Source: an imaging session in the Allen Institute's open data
# A motor cortex neuron that was paid without learning, and neighbours that quieten at reward

For nineteen minutes, one neuron in a mouse's motor cortex controlled the animal's water supply. The mouse was rewarded on three trials in four, which looks like mastery. Yet the neuron became no more active, and its bursts were not clearly timed to the task. Much of the rise and fall in success came from a slight dimming of the cell and from the experimenter's adjustments.

The task was better reflected in the neighbours, on which no reward depended. Three almost continuously active cells quietened together at reward, and two others responded to single half-millimetre steps of the water spout. Afterwards, during laser stimulation, about one recorded site in nine jumped into a bright state that usually lasted more than a minute and probably reflects injury.

## The circuit and the experiment

The upper layers of motor cortex combine sensory input with signals from the thalamus and other cortical areas, and they feed the deeper neurons that command movement. A brain-computer interface tests how flexible this circuit is by tying reward to one chosen cell, the conditioned neuron. In published work with this task, mice typically raised that cell's activity within tens of trials, about 2.2-fold by the fortieth, while most surrounding cells changed little (Daie and colleagues, 2026, preprint, PMC12991118).

Here a seven-month-old female mouse sat head-fixed in a tube. A two-photon microscope imaged primary motor cortex at a nominal depth of 100 micrometres, probably the top of layer 2/3. A virus supplied the calcium indicator jGCaMP8s without regard to neuron type. Neurons with a history of expressing the glutamate transporter VGLUT2 were also engineered to make a second indicator and the light-gated channel ChRmine. The recorded cells could therefore be excitatory or inhibitory.

Each trial began with the spout withdrawing and a tone sounding. Whenever the conditioned neuron's fluorescence exceeded a threshold, the spout stepped closer, faster for brighter signals and with a delay of about half a second. Thirteen steps, about 6 mm, within ten seconds brought the spout within reach, and the first lick released the water. The mouse knew how to collect it, typically licking 0.1 s after the spout arrived. After a reward, the next trial waited until the neuron had fallen below threshold.

Twenty hand-picked cells, the conditioned neuron and nineteen neighbours at unknown distances in the same field, were followed through four minutes of rest and 118 trials. Of these, 89 were rewarded and the last was cut short. A six-trial false start came a few minutes before the main run. All measurements below come from this one session, and percentage changes in a cell refer to its fluorescence.

## The conditioned neuron controlled the spout but showed no learning

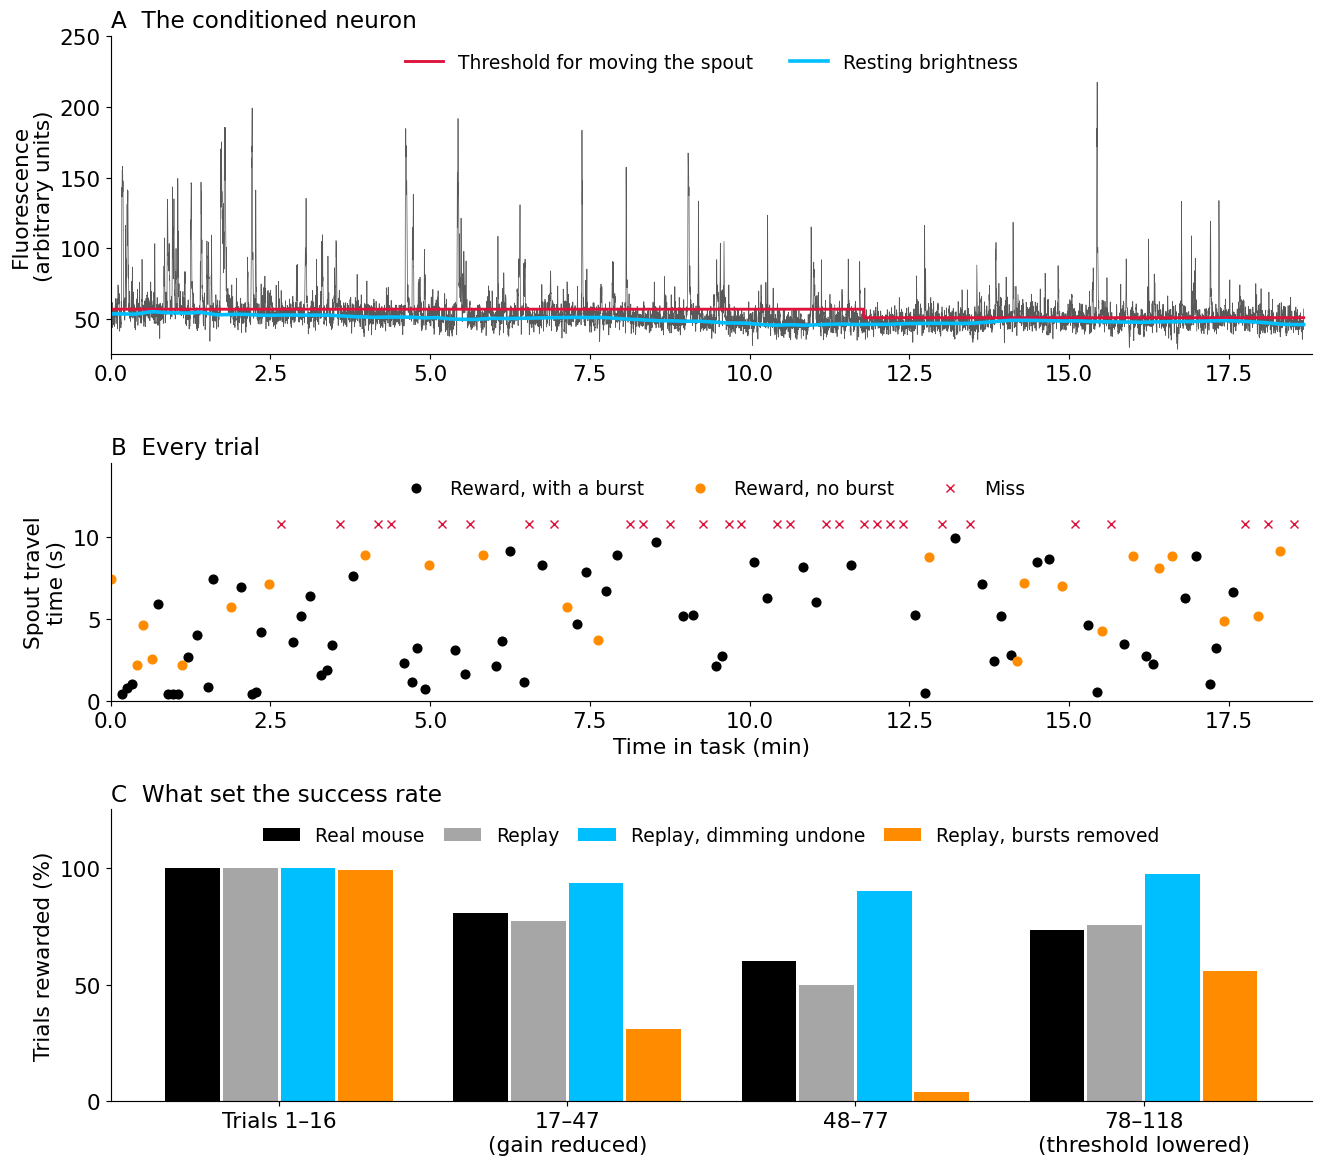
The conditioned neuron was mostly quiet, with occasional bursts (panel A). A burst here means a rise of more than 50% above resting brightness; the typical one nearly doubled the fluorescence and lasted 0.9 s. Bursts filled only 7% of trial time but produced 43% of the spout's steps. Of 69 trials in which a burst moved the spout, 66 were rewarded.

Reward did not make bursts more common. The cell produced 7.0 per minute at rest, before the task began, and then 6.3, 4.5 and 4.5 per minute in successive thirds of the task. That downward trend is too weak to trust, but there was clearly no rise. Its average signal above resting brightness nearly halved from the first third to the last. Fifteen of the twenty cells declined on this measure, and its decline was among the steepest.

Nor did the cell save its bursts for the moments when they paid. The spout was under its control 63% of the time, and 65% of its bursts began in those periods. The two seconds after the tone held 22 bursts, against 21 expected by chance. The cell did brighten by about 6% around the start of a trial, but this brought no clear gain. Replaying its signal through a model of the spout, which reproduced the real outcome on 109 of 118 trials, gave 73% success with the true start times. Random start times gave 61–75%.

Even the most impressive trials were compatible with luck. On eleven the spout arrived in under a second, and in each case a burst had begun 0.3–1.2 s before the tone. Random start times produced between three and thirteen such trials, so eleven is at the high end of chance. The simplest account is that the cell went on bursting spontaneously, much as it had at rest.

## A slight dimming shaped the success rate

The threshold lay only about 5% above the neuron's initial resting brightness, well inside the flicker of the measurement. The spout could therefore creep forward on noise and small events alone. Twenty-three of the 89 rewards came without a burst (panel B), after a median of 7.0 s rather than 3.6 s.

The first sixteen trials were all rewarded, and in replay they almost always succeeded with the bursts removed. The experimenter then roughly halved the spout's sensitivity, and success fell to 81%. Even at this setting, the signal recorded at rest would have earned 97%. Meanwhile the neuron was dimming. By trials 48–77 its resting brightness had dropped 11%, and success was 60%. The typical cell in the field had dimmed by 9%, which points to a shared cause such as bleaching or slow drift of the tissue.

So close to threshold, this small change mattered. Undoing the dimming in replay raised success in that stretch from 50% to between 77% and 90%, depending on how the dimming was undone (panel C shows the higher estimate). Near trial 78 the experimenter lowered the threshold, and real success recovered to 73%. With the old threshold, the same activity would have earned only 32%. The late recovery needs no change in the brain to explain it.

Why the circuit did not learn is a matter for guessing. Learning by reward requires that some activity patterns pay better than others. A low threshold is standard in this task, but the published version reserves the spout's top speed for the cell's largest resting burst, whereas here a modest burst reached it. Bursts were at first unnecessary, and later the same activity paid differently from one stretch to the next. Thirst may also have waned. Between the first and last twenty rewards, lick bouts shortened from 1.6 to 0.9 s, although the tongue kept its rhythm of about nine licks per second.

## Three tonically active cells quieten at reward

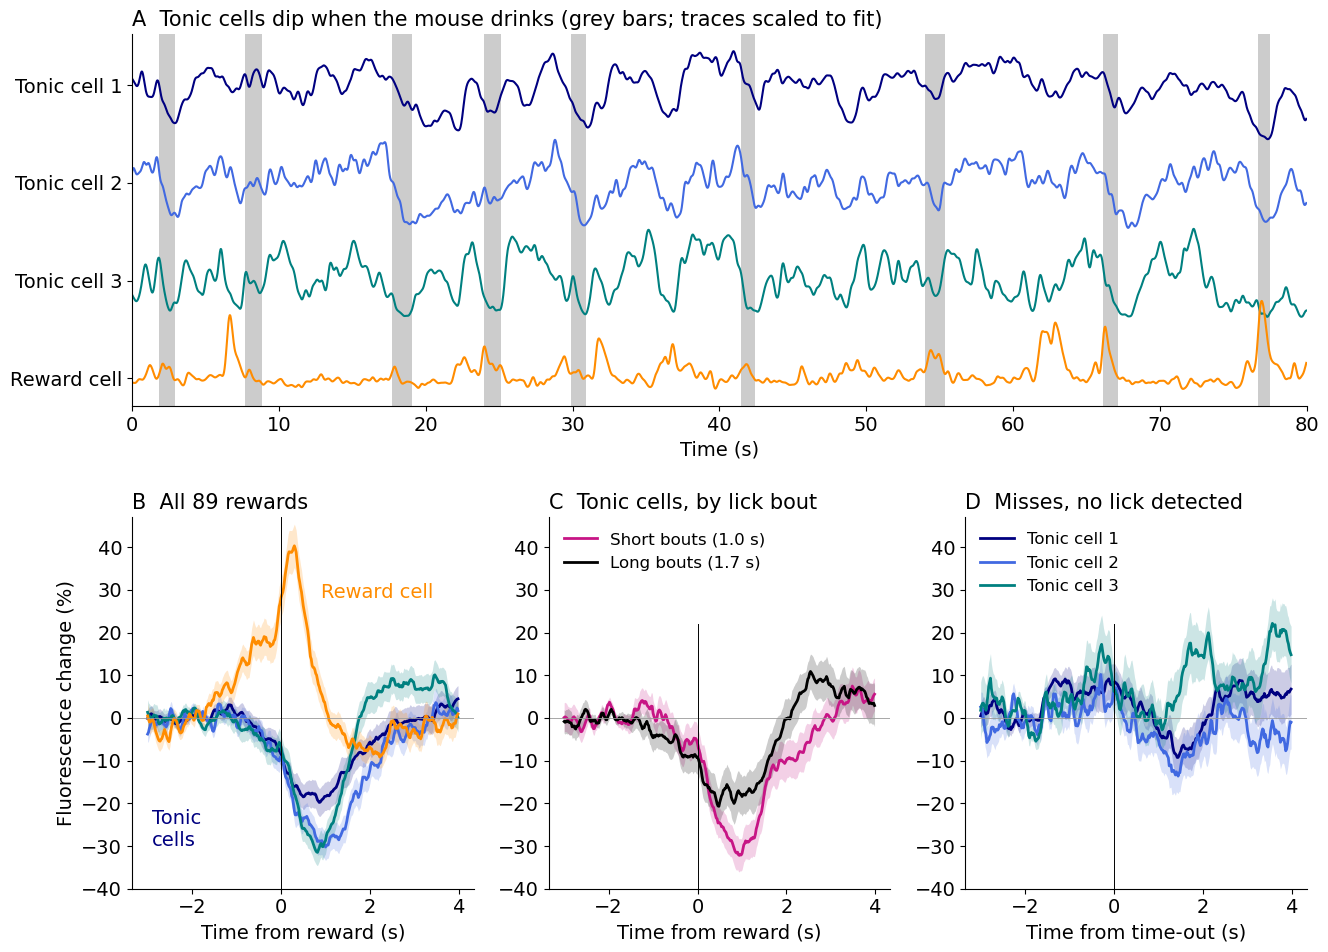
Three cells behaved in the opposite way to the conditioned neuron. They spent most of their time at two to three times their lowest brightness, as expected of cells that fire continuously, and their conspicuous events were dips (panel A). Between 0.5 and 1.5 s after reward they fell by 17%, 27% and 28% from their level two seconds before it, roughly a third to a half of the way to their lowest brightness. Each dropped on 75–83% of rewards. The decline began before the water was delivered and was deepest about a second after it (panel B; shading in the averages shows the standard error).

They were the clearest members of a broader suppression. In that window eight of the twenty cells were reliably below their earlier level, and only two were above it. Excitation came earlier. The two most strongly excited cells rose by about 35% in the first half second. One of them, the reward cell in the figure, began climbing more than a second before the water and fell back while the mouse was still drinking.

This pattern did not depend on the conditioned neuron. On rewards earned without a burst, the reward cell rose just as much (37% against 34%), and the tonic cells fell by 24–39%. Movement of the brain explains little of the suppression. The tissue did shift at reward, but the shift peaked at about 0.2 s and had largely gone when the dip was deepest. Allowing for measured motion left about 80% or more of each dip. It left only about half of the two excited cells' rise, which may therefore be tied as much to movement as to water. Stray light from surrounding tissue would tend to push cells in the same direction, whereas these moved in opposite directions.

The likely mechanism is local inhibition, or a withdrawal of steady excitation, as the animal starts to act. There is a precedent in whisker motor cortex, where about half of layer 2/3 neurons reduce their firing when whisking begins (Sreenivasan and colleagues, 2016, PMC5196025). The tonic cells here might be interneurons, in which case their dip could release other cells from inhibition. Their identity is unknown.

## The dip does not lengthen with licking

If each lick suppressed the tonic cells, longer drinking should prolong their dip. It did not. After short bouts of about 1.0 s and long bouts of about 1.7 s, their average signal was halfway recovered at the same moment, 1.6 s after reward (panel C). The dip was actually deeper with short bouts, 32% against 19%, but this went with time in the session. Short bouts came late, when all three cells dipped further; the first cell's dip grew from 7% to 29% between the first and last thirds of rewards.

The 25 missed trials that ended with no water and no detected lick brought no comparable dip (panel D). Two of the cells slipped back from an unusually high level. Measured in the same way as at reward, they fell by only 2% and 7%, within chance, and the third did not fall. In the task, then, the strong dip went with collecting water, although it did not track how long the mouse drank.

The first two cells already rose and fell together before the task. Their correlation was 0.59 at rest and 0.64 during the trials, while the third followed them more loosely. More generally, the pairs that were coupled at rest tended to be the pairs coupled in the task, with a correlation of 0.67 between the two patterns across all 190 pairs, to which shared background light and motion may contribute. Collecting water thus seems to bring on a change of state that the circuit also produces by itself. A plausible guess is a switch from waiting still to moving, such as a shift of posture. There was no running wheel, and no video was available to test this.

## Two neighbours respond to the spout's movements

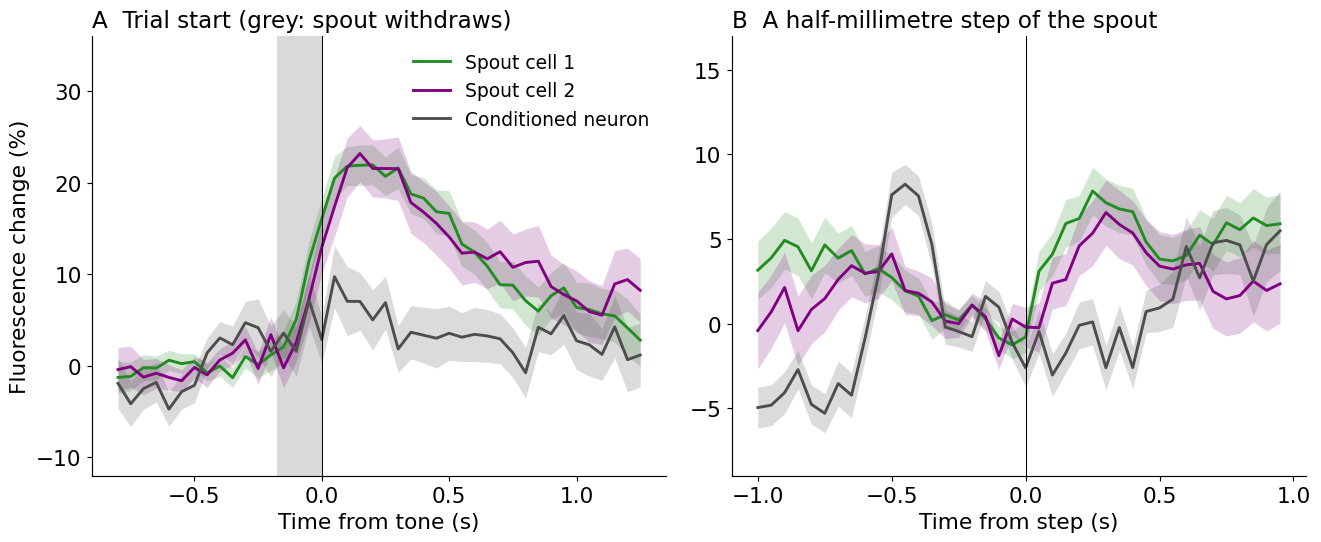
To learn this task, the brain needs news of what the spout is doing. Two cells rose by 20% at the start of a trial, and both began before the tone, while the spout was withdrawing (panel A). The clearer of the two started to rise within about a tenth of a second of the spout's first movement. It responded on 85% of trials and did not habituate, giving 19%, 22% and 20% in successive thirds of the session.

This cell also responded to the small forward steps. Across 237 steps that followed a pause in the spout's travel, it rose by 5.8% on average, starting within about a tenth of a second and peaking near 0.25 s (panel B). The average was the same in odd and even trials, but it was small beside the cell's own fluctuations, and the signal rose after only about six steps in ten. The second cell gave a similar but noisier response, of about 5%.

Panel B shows the whole loop in order. The conditioned neuron's signal flickers upward, the spout moves half a second later, and the neighbours answer. The conditioned neuron itself shows no immediate rise after the step.

The clearer cell does not seem to measure distance moved. After the ten or so misses in which the spout had barely advanced, and so had little distance to withdraw, its response at the next trial start was still 23%, although the tone may have supplied part of that. It probably reports the onset of a sound, vibration or whisker contact, or the mouse's quick reaction to one; in the published task, a pole on the spout gives feedback through the whiskers. Whatever the route, feedback about the spout reached this patch of cortex, so a complete lack of feedback cannot explain the failure to learn.

## The previous trial lingers in single cells

Success did not breed success. The mouse was rewarded on 76% of trials that followed a reward and 71% of those that followed a miss, a difference well within chance. Bursts of the conditioned neuron just before the tone occurred after 15 of 89 rewards and after none of 28 misses. However, both rewards and these bursts were concentrated early in the session, and the link was not reliable when only nearby trials were compared.

One other cell did carry the outcome forward. It too was active most of the time and dipped during drinking, by 13%. In the first two seconds of the next trial it sat 6% above its average after a reward and 8% below after a miss, a gap that held among nearby trials. The gap was already present before the tone, and the response to the tone was unchanged. This looks like a lingering state, perhaps arousal or a rebound from suppression. The shorter wait after a miss could also contribute.

Another cell marked the end of drinking. It gave a transient on a minority of rewards, about a second after the last lick, and had no comparable response after misses. Early in the session this fell about 2.5 s after reward, and it came sooner as the bouts shortened. Measured from the last lick, the rise averaged 26%, 21% and 18% in successive thirds of rewards, with no reliable decline. It may accompany a movement that follows a drink, such as swallowing or resettling the paws.

## Laser stimulation left some cells bright for minutes

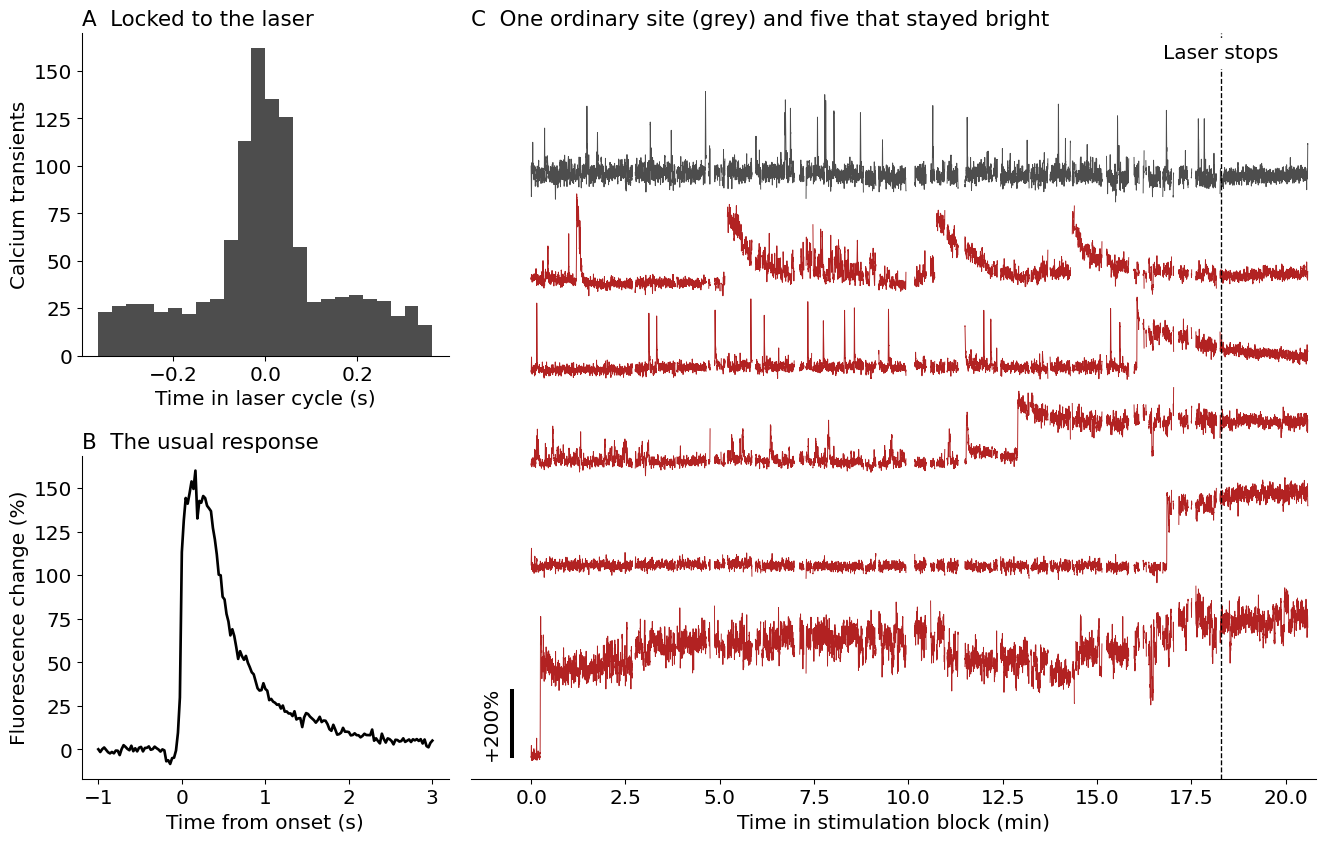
After the task, a second laser stimulated groups of four target cells 1,503 times, about once every 0.73 s, while 200 sites were monitored. Such experiments are meant to map connections. The order of targets was not available, so direct responses cannot be told from synaptic ones, but the rhythm of stimulation could be recovered.

Of all large calcium transients, 58% began within the same quarter of the laser cycle (panel A, centred on that quarter). Forty-four of the 200 sites were reliably locked to it. Their typical transient was a 150% rise that fell to half in about 0.5 s (panel B), as expected from a short volley of spikes driven through ChRmine.

Twenty-two sites did something quite different (panel C). In 25 episodes, sometimes at two or three sites at once, their fluorescence jumped, typically to 2.2 times its previous level, and stayed high for at least fifteen seconds. The median episode lasted about 80 s, and the longest lasted the remaining twenty minutes of recording. Some sites recovered, and one went through the cycle repeatedly. Nine were still at 1.5 to 5.3 times their starting brightness more than a minute after stimulation had ended, when the typical site had dimmed by 10%. The experimenter noticed it too, writing that "cells are getting very bright". None of the twenty task cells had such an episode during rest or the task.

A step that can last minutes at a few sites is hard to explain by ordinary spiking or a shift in focus. The more likely cause is calcium overload, from a damaged membrane or prolonged depolarisation. Focused femtosecond light can by itself raise calcium in cultured cells (PMC2324058).

There is one further clue. The image went blank 36 times, nearly always beginning in the same half of the laser cycle, as if a flash had tripped the detector's protection. These gaps filled 12% of the recording, yet 10 of the 25 episodes began during one. Injury remains an inference, and whether the cells survived is unknown. Any connection map from this block would describe a circuit that the measurement was itself changing.

## What this session adds

This patch of motor cortex held several ingredients for learning: a cell whose bursts almost guaranteed water, neighbours that reported the spout's movement, and a strong change in local activity at reward. Over nineteen minutes they were not enough to strengthen the rewarded cell. One mouse, whose earlier training is unknown, and twenty selected cells cannot show why, or how often this happens. They do show that a 75% success rate can arise from activity like that seen at rest, and that the cells most engaged by a task need not include the one being paid.

